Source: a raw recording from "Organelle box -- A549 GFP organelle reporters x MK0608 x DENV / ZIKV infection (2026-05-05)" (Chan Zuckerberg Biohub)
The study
Live human A549 lung adenocarcinoma cells carrying one GFP organelle marker and one mCherry virus reporter are imaged in 3D every 6 h on a spinning-disk confocal, with or without dengue or Zika virus, and with the antiviral MK-0608 or its solvent DMSO.

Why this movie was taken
It is one of 16 fields of the uninfected, DMSO-treated control well E2; with this marker there are also uninfected MK-0608 (E3) and Zika plus DMSO (E4) wells. Four panels show one field: top left, GFP-SEC61B (endoplasmic reticulum), a maximum projection that may not span the cells' whole depth; top right, label-free phase, one plane; bottom left, mCherry pAL17, a Zika translocation sensor (from general knowledge, such sensors are anchored in the endoplasmic reticulum and enter the nucleus once cut by viral protease); bottom right, merge, GFP green and mCherry magenta. 0.353 µm per pixel. Only 4 frames, at 0, 6, 12 and 18 h after the first, so cells may move, divide or detach unseen. Gamma 0.7, fixed contrast; bright parts can saturate. No bleaching, drift or focus correction. Fields of one well may overlap.

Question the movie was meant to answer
Without virus or drug, how do the cells, the endoplasmic reticulum marker and the sensor look over 18 h, and does anything change?

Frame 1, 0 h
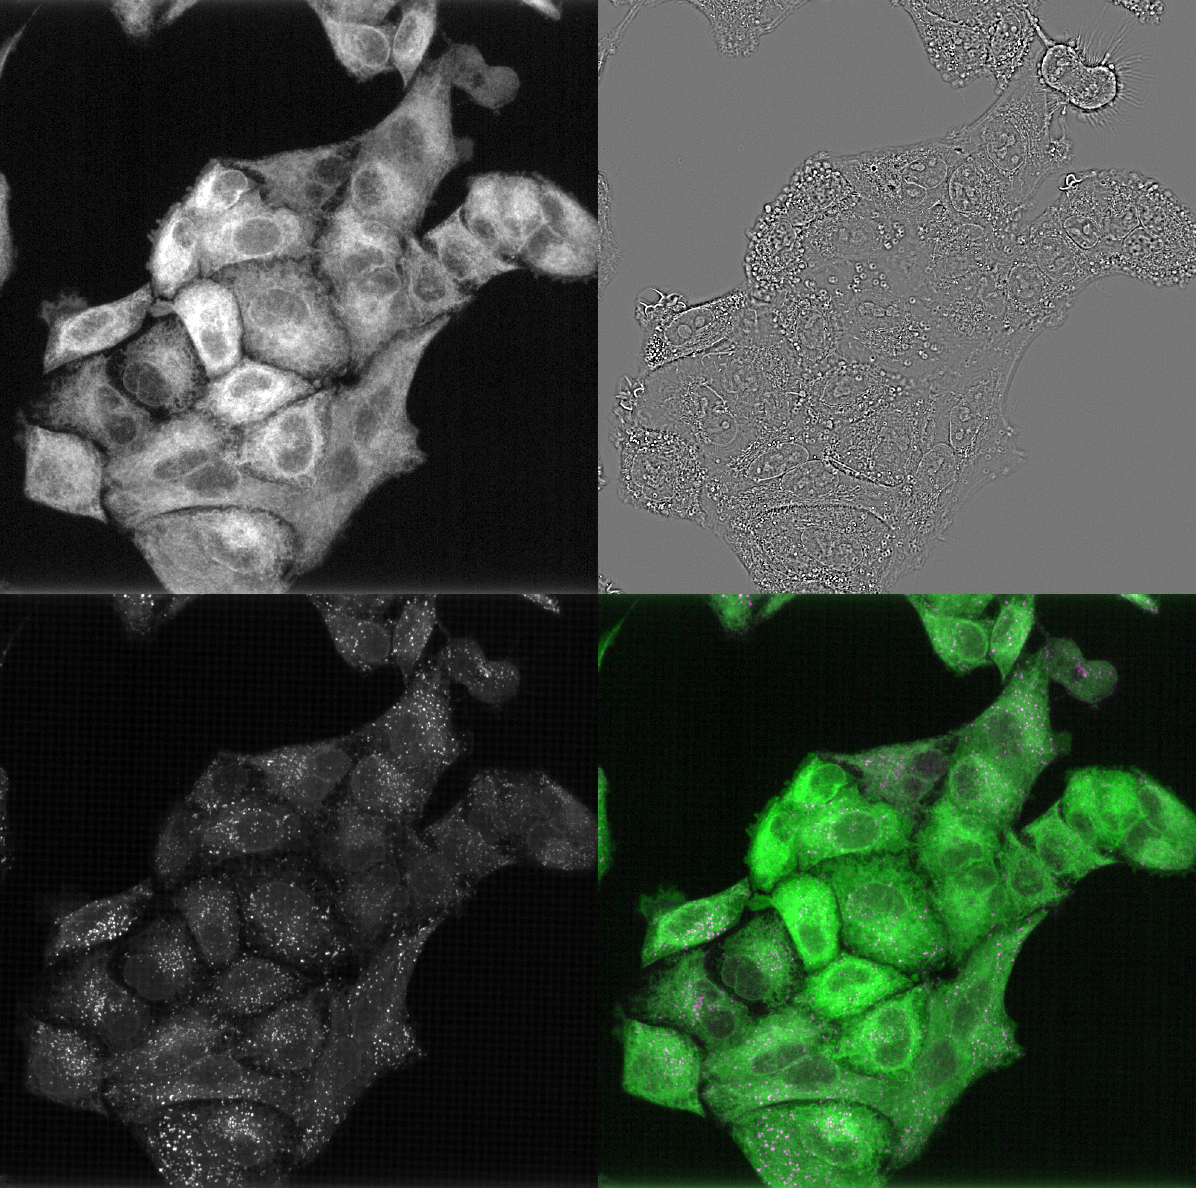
These A549 cells form a cohesive epithelial island with free edges, and each carries two reporters. GFP-SEC61B, a subunit of the channel that moves new proteins into the endoplasmic reticulum (ER), marks ER membrane. It fills the cytoplasm, thins toward the cell margins and rims the nuclei, because the nuclear envelope is continuous with the ER. Its brightness differs severalfold between neighbours, probably reflecting unequal expression and cell thickness.

The pAL17 sensor should stay tethered to ER membrane until Zika protease cuts it and its mCherry part enters the nucleus, as in a similar published flavivirus reporter (PMC9640912). Here, without virus, the sensor draws a thin rim around many nuclei, as a protein held in ER and nuclear envelope would. Nuclei hold only a faint haze, roughly at cytoplasmic level, so most sensor looks uncleaved. Many bright puncta also dot the cytoplasm, often clustered beside the nucleus. They are probably sensor in lysosomes, where some red fluorescent proteins outlast their fusion partner (PMC10085801), though aggregates are possible.

The cells look healthy: most are spread, with intact nuclei and visible nucleoli. At the upper edge, one two-lobed, rounded body holds on by fine retraction fibres, most likely a cell finishing division, although a detaching cell could look similar. The next 18 h test whether growth and solvent alone disturb the ER or move the sensor, the baseline for judging Zika and MK-0608.

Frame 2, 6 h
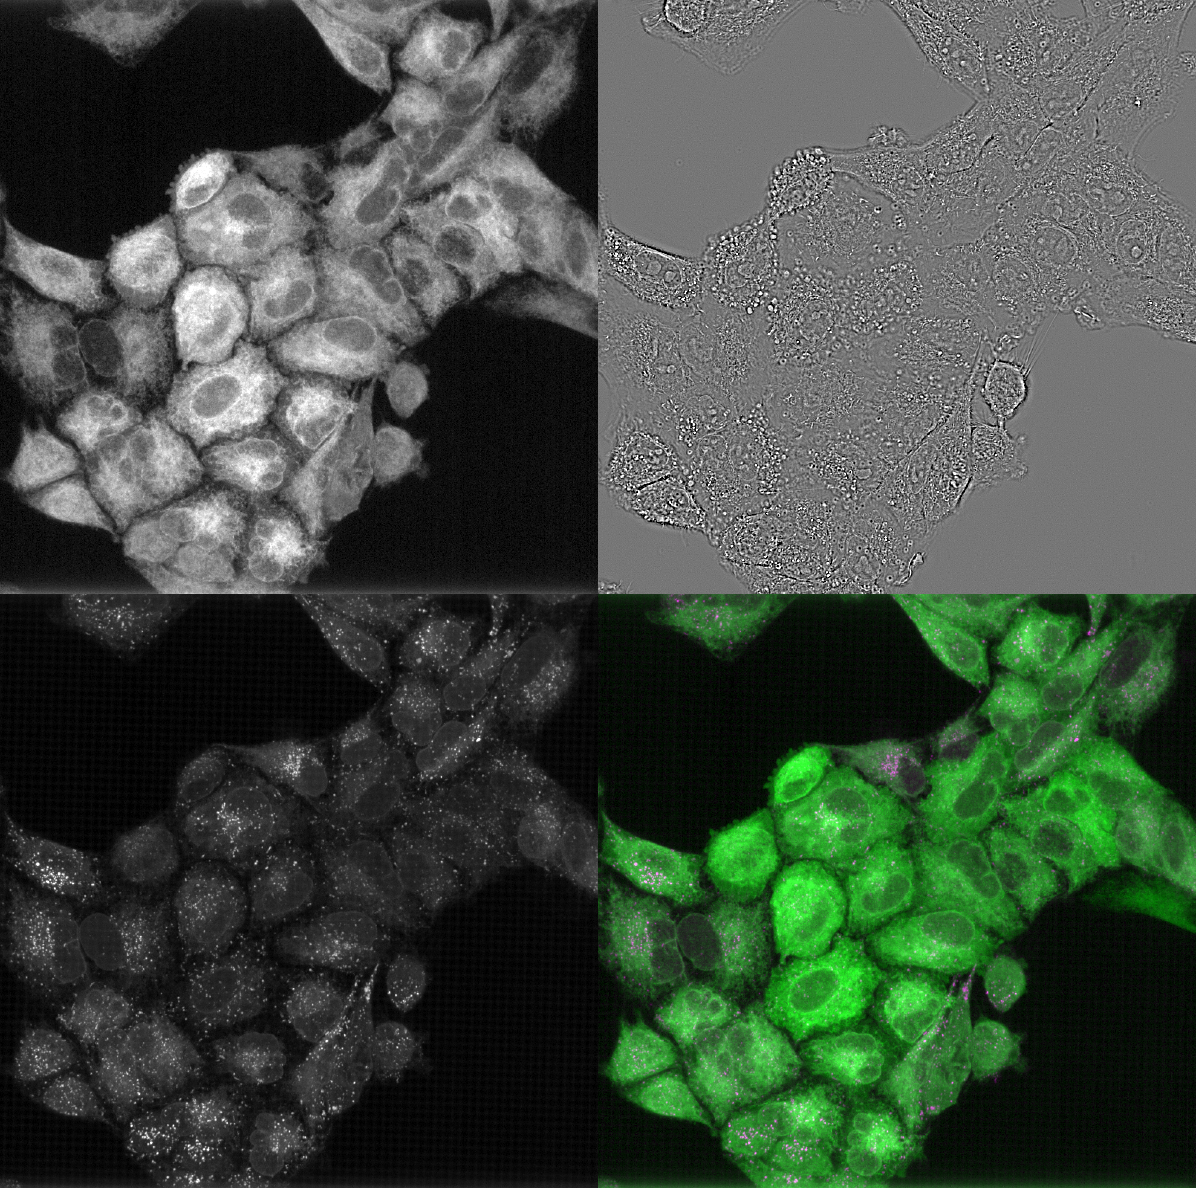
The A549 sheet is rearranging and closing its gaps. Cells around the upper free edge now form a broad, continuous bridge to the group above, where only a thin arm of cytoplasm reached at 0 h, and the notch on the right has filled. Cells cover about 64% of the field, up from 53%. Migration and spreading probably did most of this, perhaps with some division, but 6 h gaps leave many identities uncertain. The two-lobed body is gone from its site, now occupied by spread cells; its daughters may be among them, or it may have detached. Two compact cells now sit at the lower right edge, the rounder one held by fine fibres: recent daughters are possible, but so is poor attachment.

The ER still fills the cytoplasm and rims the nuclei, and the cell-to-cell brightness differences persist. At the upper edge, where one GFP-dim patch held two adjoining nuclei at 0 h, two dim cells now lie side by side; overlapping cells may have moved apart, or a binucleate cell may have split. In the larger one, sensor puncta have packed tightly beside the nucleus, as lysosomes carried inward along microtubules would. Nuclei keep the same faint, smooth sensor haze as at 0 h, close to cytoplasmic level, so this looks like uninfected background.

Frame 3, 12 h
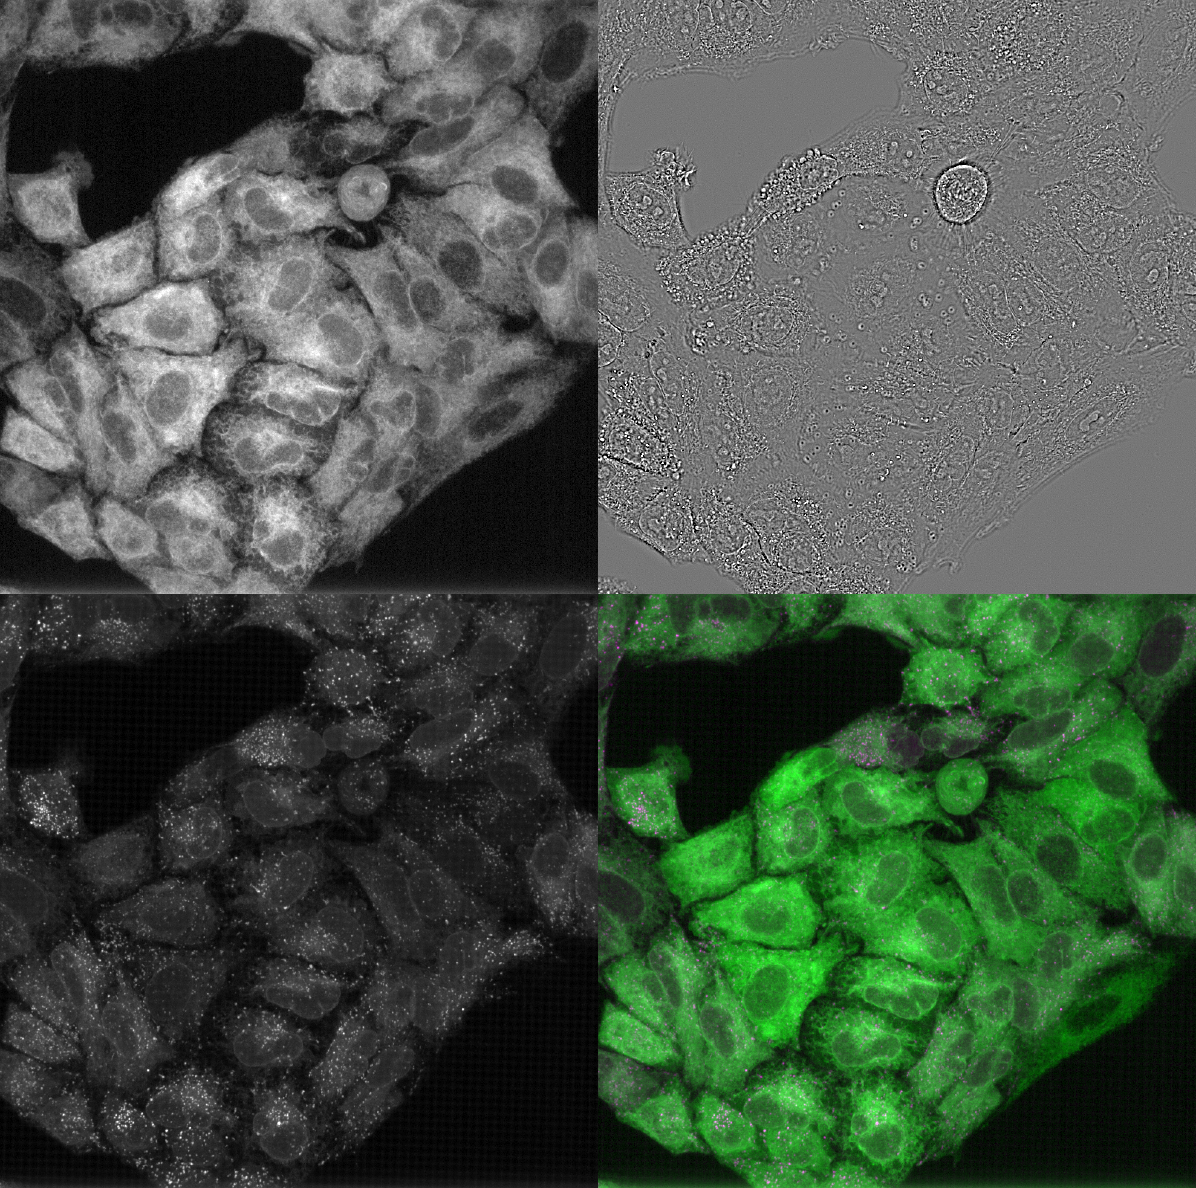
The A549 sheet keeps spreading and tightening. Cells have filled more of the right-hand bay and formed a smooth, stretched lower right edge, while the upper gap is smaller and ringed by cells on most sides. The two compact cells at that lower right edge are no longer recognisable among flat neighbours; they may have respread, which would argue against poor attachment, but detachment remains possible. Several of the brightest, rounded cells now look flatter and dimmer in GFP-SEC61B, probably because the ER is spread through thinner cytoplasm, although bleaching could contribute. Lacy ER is clearer at some margins.

Within the sheet, one cell has rounded up on fine retraction fibres. Its ER surrounds a small dark centre with no normal nuclear rim, so it is probably in mitosis, with chromosomes occupying the ER-free space.

The dim cell's puncta now look more dispersed, so the earlier gathering was probably ordinary organelle movement. Its nuclear sensor haze persists, but no nucleus fills strongly, consistent with uncleaved sensor.

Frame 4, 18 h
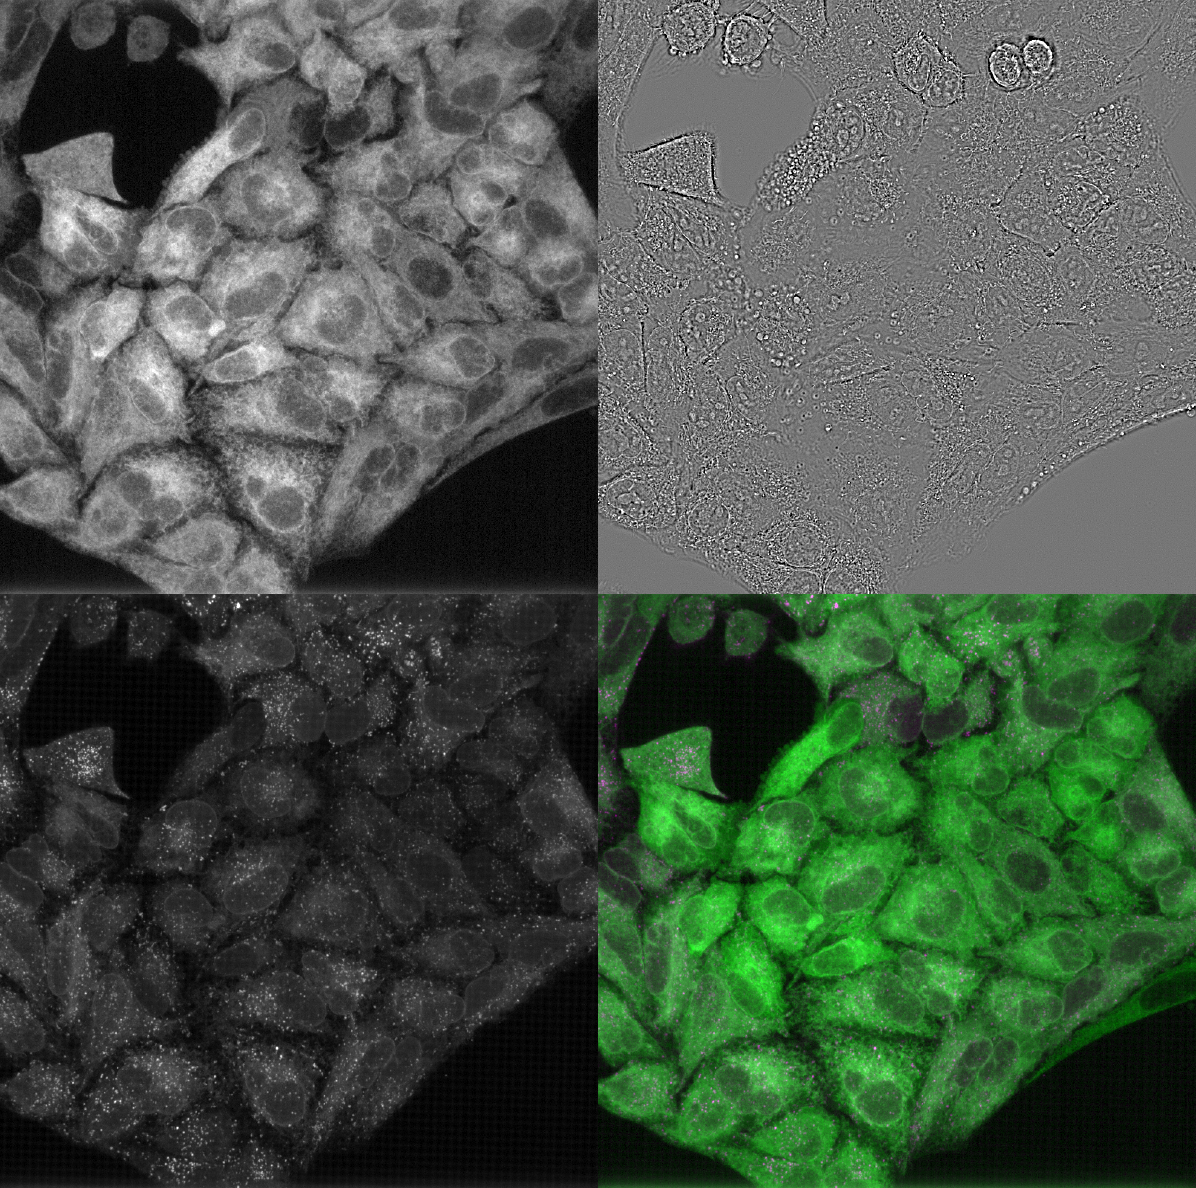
The A549 sheet keeps remodelling, but expansion has slowed: cells now cover about 84% of the field, against 81% at 12 h. Cells have advanced into the upper gap from its right side. The lower right margin has moved out only at its far right end, while the rest held still or drew back slightly. That leaves a smooth, concave edge, as stretched edge cells under tension often form. Closure is not uniform: two rounded cells with fine fibres now stand at the top of the gap, where spread cells lay at 12 h. They may be newly divided daughters or cells losing attachment. Nearby, two compact cells press together, each with its own nucleus, and could also be recent daughters. Farther right, a refractile doublet raises the same ambiguity.

The rounded, probably mitotic cell has gone and flat cells occupy its site, consistent with division and respreading, though its daughters cannot be identified.

GFP-SEC61B still marks lacy ER and intact nuclear rims. A few small, dense patches at cell margins probably reflect locally thicker or overlapping ER. Sensor remains in puncta, nuclear rims and faint haze, with no strong nuclear filling. Over 18 h the puncta gradually lost weight, from about 15% to 9% of the sensor signal, while the haze held steady. Dilution as cells grow, lysosomal breakdown or bleaching of older sensor could explain this. Otherwise ER organisation and sensor location stayed broadly stable: the expected baseline without viral protease.

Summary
These A549 cells form an epithelial sheet that spreads, rearranges and probably divides while its endoplasmic reticulum (ER) keeps its overall organisation. GFP-SEC61B marks ER membrane, which is continuous with the nuclear envelope, so it fills the cytoplasm and rims nuclei at every time point. Without viral protease, the pAL17 sensor should stay tethered to ER, and it appears as nuclear rims, faint haze and puncta throughout.

At 0 h the island has deep free edges and cells cover about 53% of the field; cover then rises to 64, 81 and 84%. By 6 h cells bridge the upper side broadly and fill the right-hand notch. The largest advance comes by 12 h, when cells nearly ring the upper gap and form a stretched lower right edge, while one rounded, probably mitotic cell has lost its normal nuclear rim. By 18 h flat cells occupy its site, new rounded cells stand in and beside the gap, and the lower right edge has nearly stopped. Migration, spreading and division cannot be separated. The brightest ER signals fall more than the typical one, probably because cells flatten, with bleaching possible.

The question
The movie partly answers the question. Cell arrangement and shape change clearly, but ER organisation stays normal and the sensor does not move into nuclei. Nuclear haze is present from 0 h and does not rise. By contrast, in one Zika-infected field of this set at 18 h, many nuclei fill with roughly three times the nuclear sensor signal seen here, and SEC61B condenses into dense masses beside the nucleus. Neither happens here, so both are responses this control can be judged against.

One slow change does occur without virus: puncta fall from about 15% to 9% of the sensor signal while the haze holds steady. Two other fields of this well and one uninfected MK-0608 field show the same, so fading puncta alone are not a sign of infection. Dilution by growth, lysosomal breakdown or bleaching could cause it. Puncta position varies too: one dim cell's puncta gathered at 6 h and dispersed by 12 h.

Rounded cells at 0, 6, 12 and 18 h leave division and detachment unresolved. Four frames also miss brief events, and one field cannot represent the well or show DMSO's own effect without an untreated control.

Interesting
First, a thin, elongated edge cell shows GFP-SEC61B with almost no sensor at 6 h on the right, and similar ones appear at the lower right edge at 12 and 18 h. Another field of this well holds sensor-poor cells that are bright for GFP-SEC61B and not just thin edges, so sensor expression is probably patchy or silenced, and infected cells could be missed. I am fairly confident the signal is low; identity over time is uncertain. Sorting cells by mCherry and staining for the sensor would test this.

Second, several cells seem to hold lobed or multiple nuclei, for example near the lower edge at 6 and 18 h. This could reflect failed cytokinesis or aneuploidy, but overlapping cells in projection could mimic it. I am moderately confident; DNA and membrane labels in the 3D stacks would decide.

Third, some cells carry many refractile granules, notably at the upper left edge at 0 h and beside the gap at 18 h. The outermost ones project beyond the cell margin, and faint GFP-SEC61B knobs project there too, so many are probably surface blebs on cells that otherwise look intact. Those over the cell body could still be lipid droplets or lamellar bodies; a membrane dye with BODIPY would tell them apart.

